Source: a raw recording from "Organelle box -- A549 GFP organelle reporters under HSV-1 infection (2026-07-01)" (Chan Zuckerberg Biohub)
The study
Live A549 human lung adenocarcinoma cells, each well carrying one GFP-tagged organelle marker, are left uninfected or infected with mCherry-tagged herpes simplex virus 1 (HSV-1) at MOI 3 and imaged on a spinning-disk confocal every 3 h.

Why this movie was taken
It is one of 16 infected fields (well B1) filmed with this marker; 9 uninfected fields (well A1) are the control. The collection records different organelles during infection; this field was not chosen for what it shows. Top left: GFP-tagged NPM1, a nucleolus marker, as a maximum projection that may not span the cells' whole depth. Top right: label-free phase, one plane. Bottom left: the virus's mCherry, which fills infected cells, one plane. Bottom right: Hoechst (DNA), one plane. There are 7 frames, at 0, 3, 6, 9, 12, 15 and 18 h after virus was added; 0.351 µm per pixel. Cells can move, divide or detach unseen between frames. Fluorescence is reduced in size and shown at fixed contrast with gamma 0.7; the brightest parts can saturate. Bleaching, drift and focus are uncorrected. Fields of one well may overlap and are not independent replicates.

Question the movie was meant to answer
Do NPM1-GFP, the DNA stain, cell shape and viral mCherry change over 18 h after virus addition, and if so when and in which cells?

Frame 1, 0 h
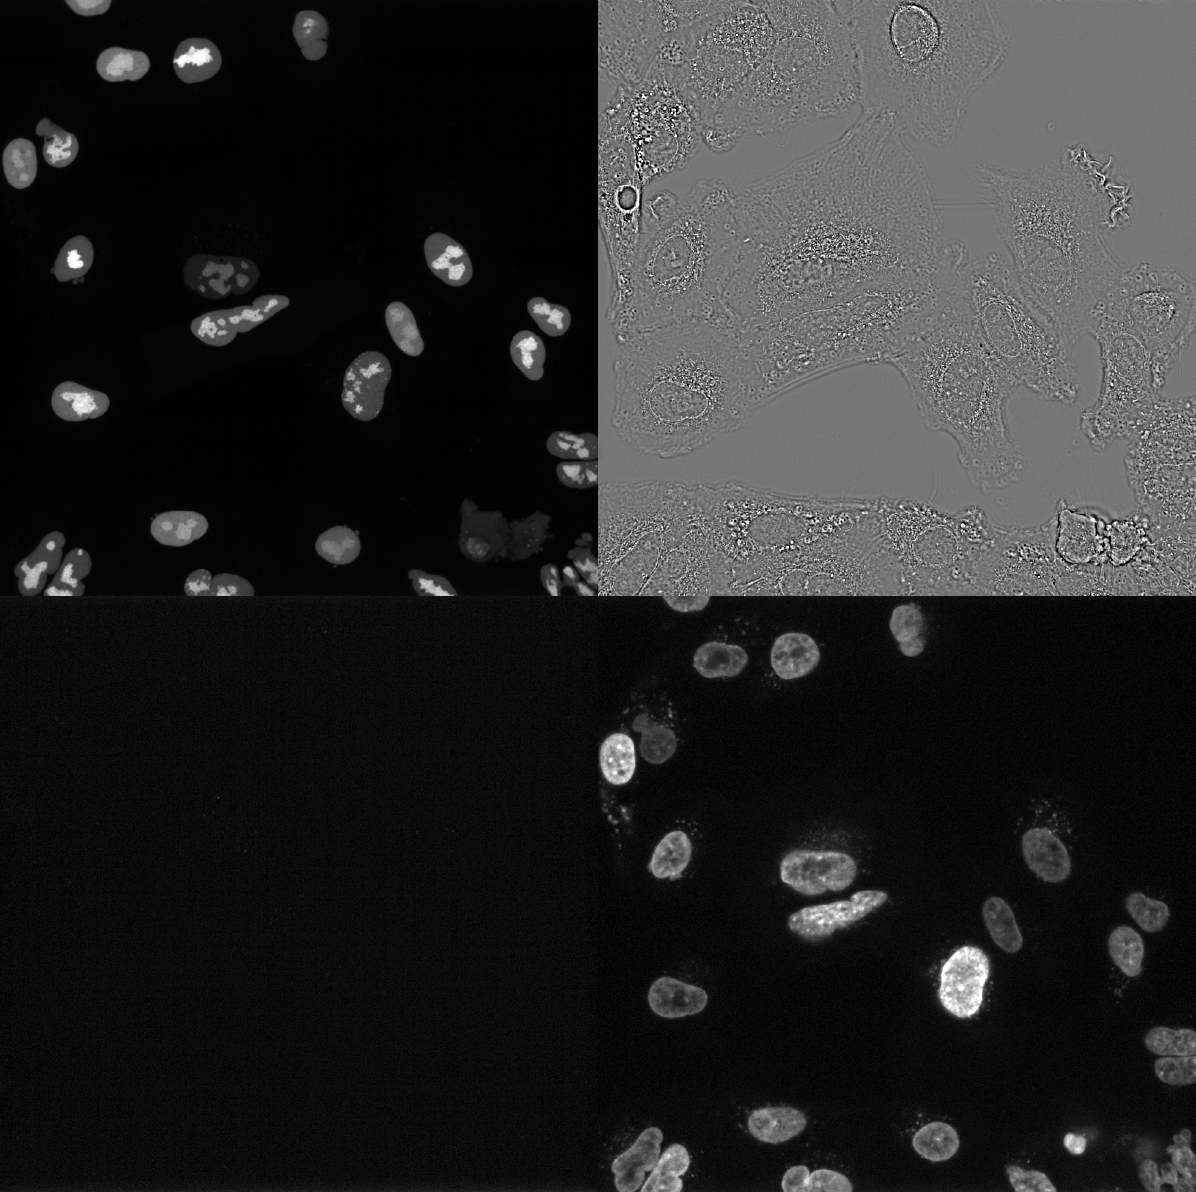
These A549 cells are at the starting point of infection, with well-formed nucleoli and no detectable viral gene expression. NPM1 is an abundant RNA-binding protein that concentrates in the outer, granular layer of the nucleolus, where ribosomal subunits are assembled, and it exchanges constantly with the nucleoplasm. Its distribution therefore reports how well the nucleolus holds together, not how fast it makes ribosomes. Most nuclei here keep NPM1-GFP in one or a few large, lobed nucleoli over a dimmer nucleoplasm. About five hold a larger share in the nucleoplasm, and some large nuclei carry many smaller nucleoli, so cells differ before the virus could have acted. Hoechst fills the nuclei with textured chromatin, and the cells are flat and well spread, with open ground between groups. Near the lower right edge two small, rounded, blebbing bodies lie side by side, with weak NPM1 spread through both and a compact DNA mass in one. They could be a dying cell or a division that is finishing abnormally; either is too early to blame on HSV-1.

HSV-1 delivers its genome to the nucleus, transcribes it with host RNA polymerase II and builds replication compartments there; in other work these push host chromatin to the nuclear edge (PMC6832731), and nucleolar proteins are redistributed (PMC3019417). Viral mCherry is at background, as expected before reporter synthesis. The experiment asks whether NPM1 and DNA reorganise as mCherry rises, and whether this happens cell by cell.

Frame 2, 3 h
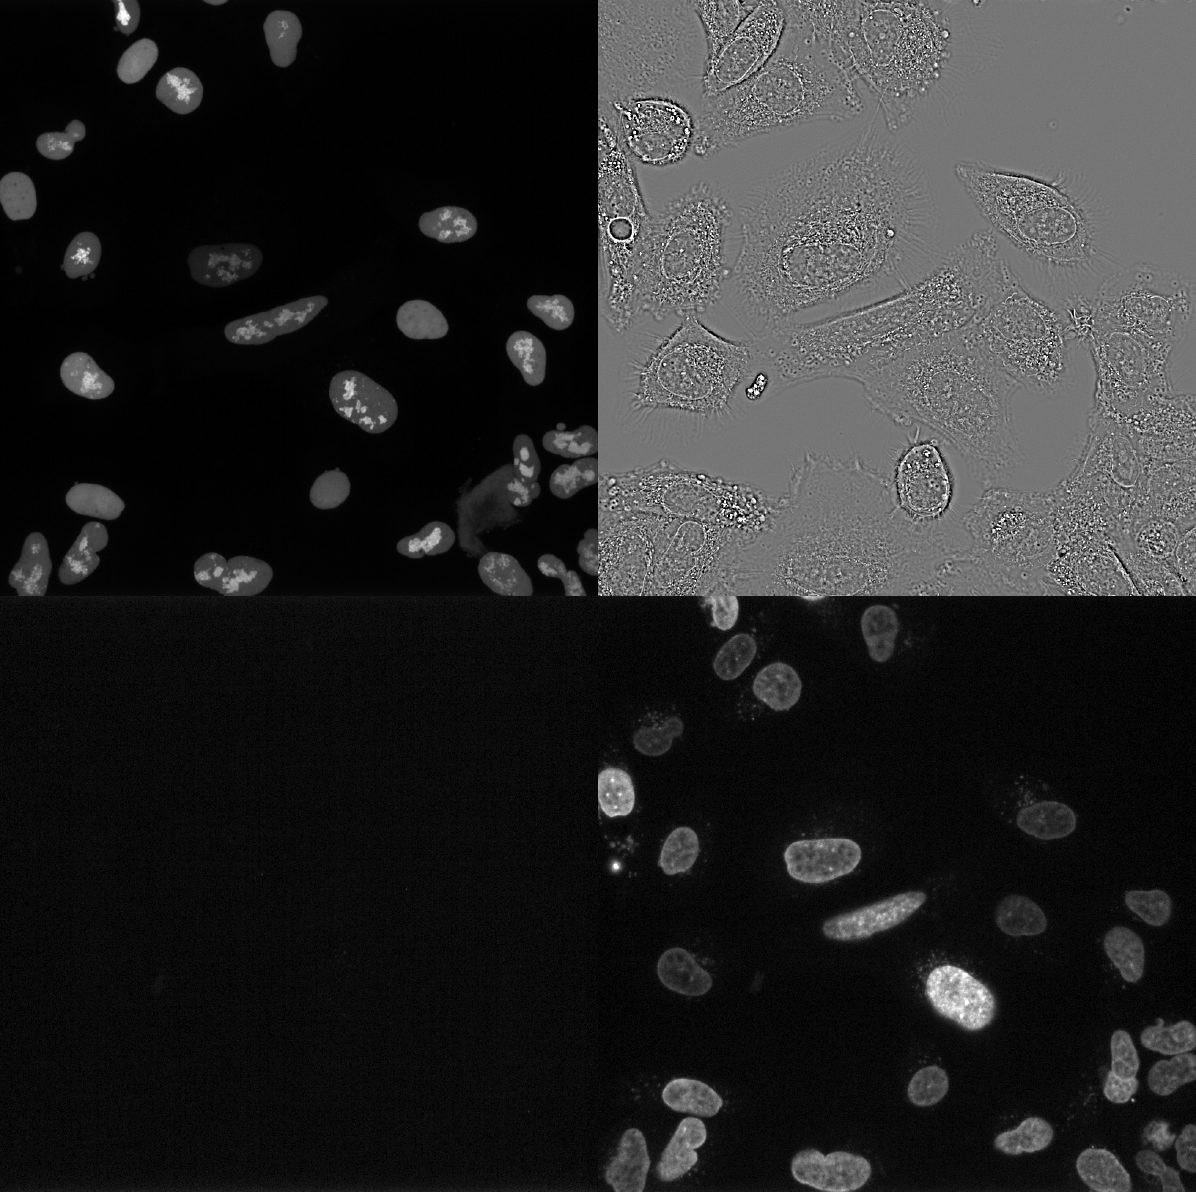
NPM1 has begun to leave the nucleolus, and cells differ sharply in how far it has gone. The five nuclei that already held the larger nucleoplasmic share at 0 h, at the left edge, near the top, near the centre right and two in the lower field, now hold NPM1 almost evenly, with no distinct nucleoli. Most others keep nucleoli that are thinner, more lace-like and dimmer, so the typical contrast of nucleolus over nucleoplasm falls from about 3.8-fold to 2.7-fold, while the large nucleus with the strongest Hoechst signal still has compact clumps. The nuclei stay GFP-positive, so redistribution fits better than simple loss.

Viral mCherry remains at background and Hoechst still fills the nuclei, so this precedes detectable reporter and gross chromatin displacement. Three uninfected fields imaged the same way keep bright nucleoli at 3 h (about 4.2- to 4.4-fold), so light and Hoechst alone are unlikely causes. Early viral genes are the likely agents; in other work HSV-1 redistributes NPM1, and the viral protein UL24 alone can do it (PMC3019417). A stress response to the inoculum remains possible, because NPM1 also leaves the nucleolus under various stresses (PMC5133708). Several cells have also contracted, leaving fine retraction fibres, which the uninfected cells do not show at this stage.

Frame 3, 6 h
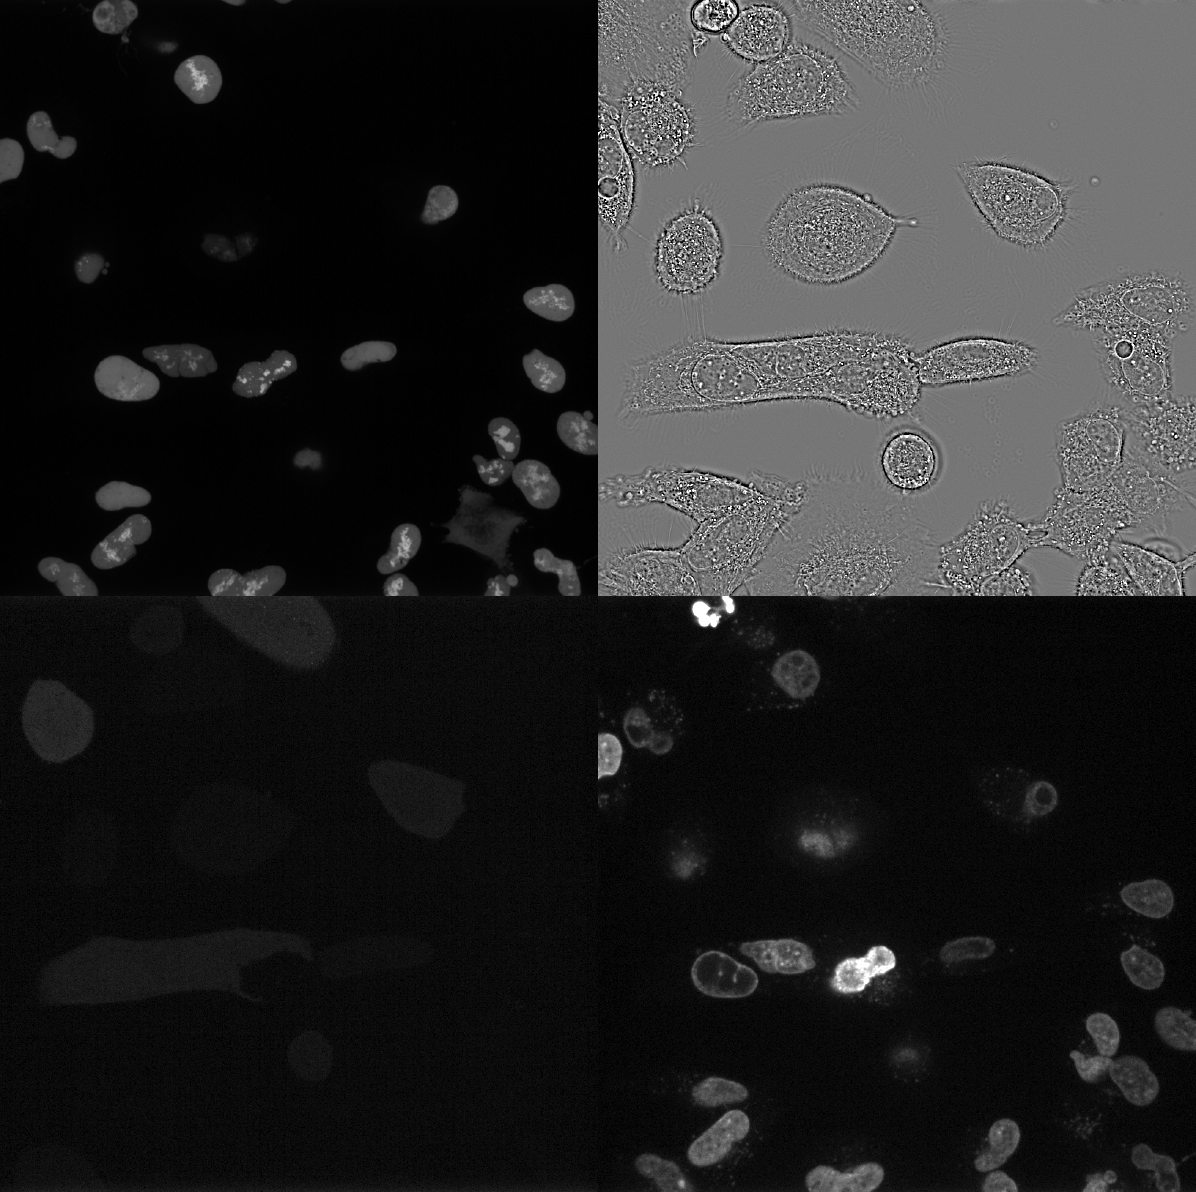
Viral gene expression is now detectable and differs from cell to cell, and nuclei are being remodelled in the same cells. Faint mCherry fills several cells but stops sharply at the neighbour with the strongest Hoechst signal, which still holds compact NPM1 clumps. In three of the brighter mCherry cells, one nucleus has Hoechst pushed into a rim around a hollow interior while NPM1 is nearly even. This fits growing viral replication compartments displacing chromatin, though no viral DNA is marked. Cells in the lower-right cluster lack mCherry and keep nucleoli and filled nuclei.

Two cells that were separate at 3 h, the spiky one at left and the elongated one beside it, have apparently fused. Their nuclei now lie in one long central body with mCherry equally bright around both, although one nucleus is hollow and the other still laced with nucleoli. Tight overlap of two equally bright cells is the less likely alternative.

The 3 h dispersal was an imperfect forerunner. Of the five early-even nuclei, those near the top, at centre right and in the lower field are now in weakly positive cells, but those at the left edge and lower left still lack mCherry and keep filled chromatin.

Many cells have retracted and rounded, uncovering substrate while uninfected cells keep spreading, and probably lifting blurred nuclei out of the Hoechst plane. One mCherry-poor cell at the top has condensed, fragmented DNA, resembling apoptosis.

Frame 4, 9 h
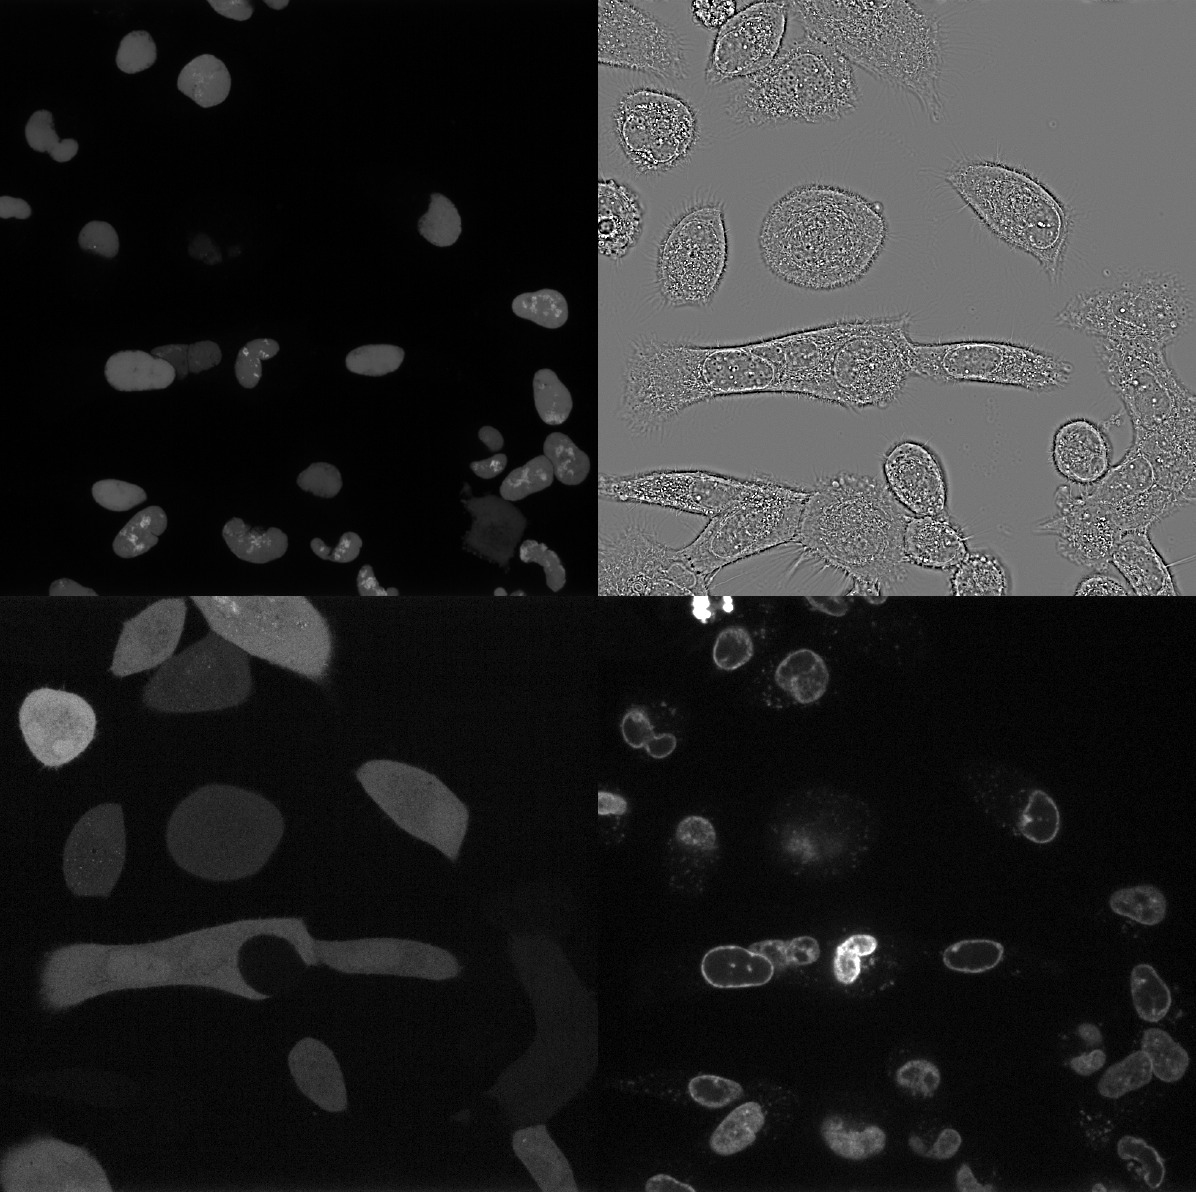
Viral gene expression accelerates over this interval, and nuclear remodelling spreads to more infected cells. mCherry rises steeply in every cell positive at 6 h and appears in new ones. In the right-hand cluster a trace fills one continuous body holding several nuclei, with a step down to the cell above; some of these cells looked separate at 6 h, so further fusion is likely. Two mCherry-positive nuclei that still held nucleoli, one near the top and the laced one in the long central cell, now hold nearly even NPM1 over patchy chromatin. The strongly Hoechst-stained neighbour stays close to mCherry background and keeps NPM1 clumps, though they are smaller and fainter. In other work HSV-1 UL24 disperses NPM1 (PMC3019417), a plausible cause here.

The centre-right and upper-right nuclei now have thin Hoechst rims around wide interiors, fitting enlarging replication compartments. At lower right, an mCherry-positive nucleus looks hollow yet keeps NPM1 clumps, so the two changes need not coincide.

The lower-left nucleus that was already even at 3 h is now hollowing with barely detectable mCherry, while the left-edge cell remains negative, so early dispersal does not set when the reporter appears. Some rounded cells have re-elongated, so contraction is partly reversible.

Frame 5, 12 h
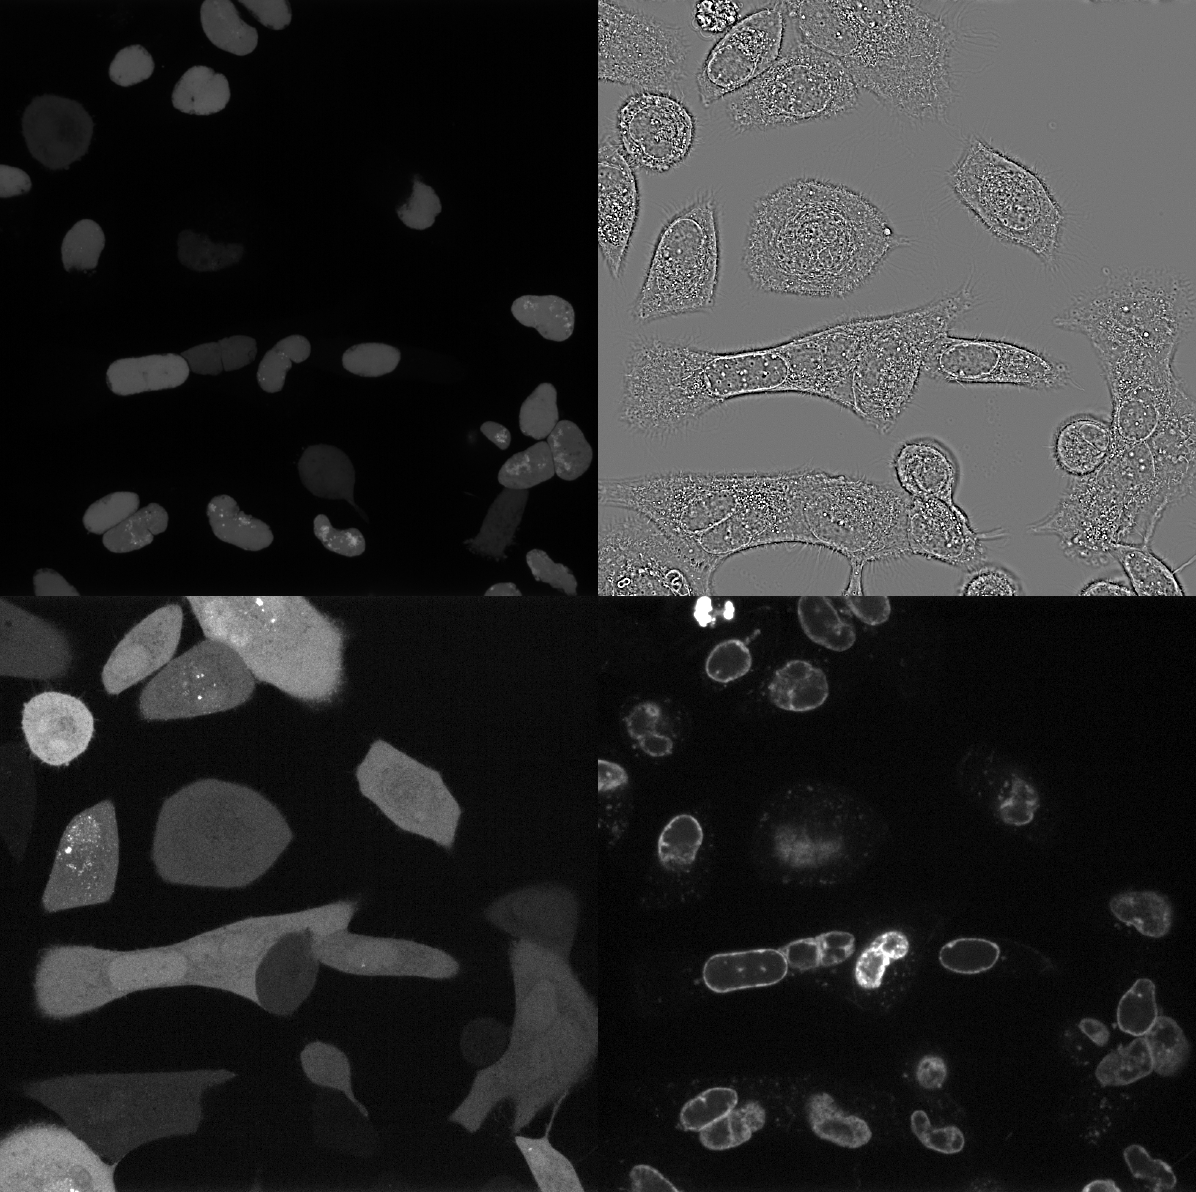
Infection now reaches most of the remaining holdouts, while some advanced cells stop confining NPM1 to the nucleus. The strongly Hoechst-stained cell has become weakly mCherry-positive, and its NPM1 clumps have mostly dissolved over patchier chromatin. In the right-hand cluster mCherry rises clearly; one nucleus there has lost its nucleoli and hollowed while neighbours keep clumps, so nuclei still respond at different times.

At lower left, the elongated cell and its neighbour have apparently fused. At 9 h only the elongated one held a trace of mCherry, and a border lay between them; now the reporter is equally bright around both nuclei and ends sharply at the next cell. One nucleus has a hollow interior with even NPM1, the other still keeps clumps.

In the very bright rounded cell at upper left, and in a tailed cell in the lower field, NPM1-GFP has fallen in the nucleus and fills the cell body at about the same dim level. Neither has mitotic-looking chromosomes, so a leaking or ruptured nuclear envelope is more likely than division, though altered transport is possible. The centre-right cell shows a much fainter cytoplasmic rise. The hollow nucleus at upper right has crumpled, perhaps also from damage. Two cells have gained bright mCherry puncta, perhaps aggregates or lysosomal reporter.

The left-edge cell, negative at 9 h, is now faintly positive; with nearly every cell converting, early dispersal cannot be credited as a predictor.

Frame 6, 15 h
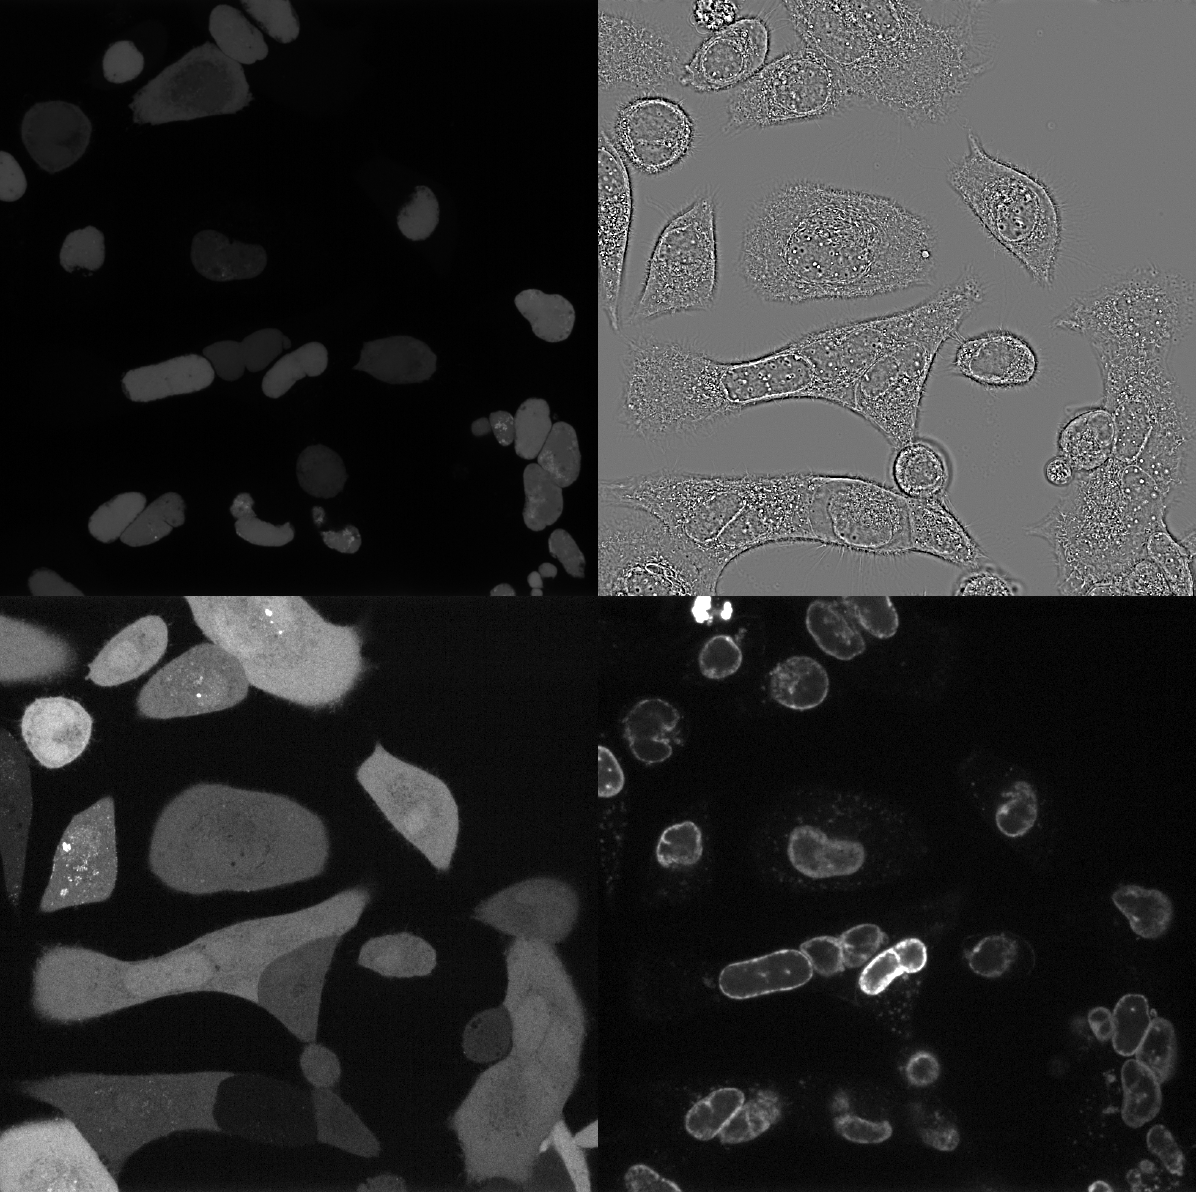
The late nuclear changes spread to the slower cells, and two more advanced cells release NPM1. In the puncta-bearing cell near the top and the centre-right cell, which has contracted to an oval, NPM1-GFP now fills the body dimly. In the centre-right cell, whose cytoplasm held only a faint excess at 12 h, nucleus and cytoplasm have become equal, so release is slight at first and then nearly complete within 3 h. In the top cell the nucleus is darker than the cytoplasm, yet its Hoechst rim persists. A leaky envelope or altered transport therefore fits better than nuclear disintegration. A faint cytoplasmic rise now also appears in the small oval cell near the top, the large top cell and the upper-right cell.

The strongly Hoechst-stained cell has lost its last NPM1 clumps and its chromatin now outlines hollows, while its mCherry rises. Right-hand cluster nuclei follow, with clearer rims and fewer clumps, as expected if replication compartments are expanding on delayed schedules. In the lower field, one nucleus with barely detectable mCherry has become lobed and lost most clumps, so reporter brightness does not strictly time remodelling. The small rounded cell beside the cluster remains dim and keeps clumps.

The crumpled upper-right nucleus has partly rounded again, so crumpling alone was not collapse. The left-hand cell's mCherry puncta have coarsened, probably by aggregation or lysosomal accumulation.

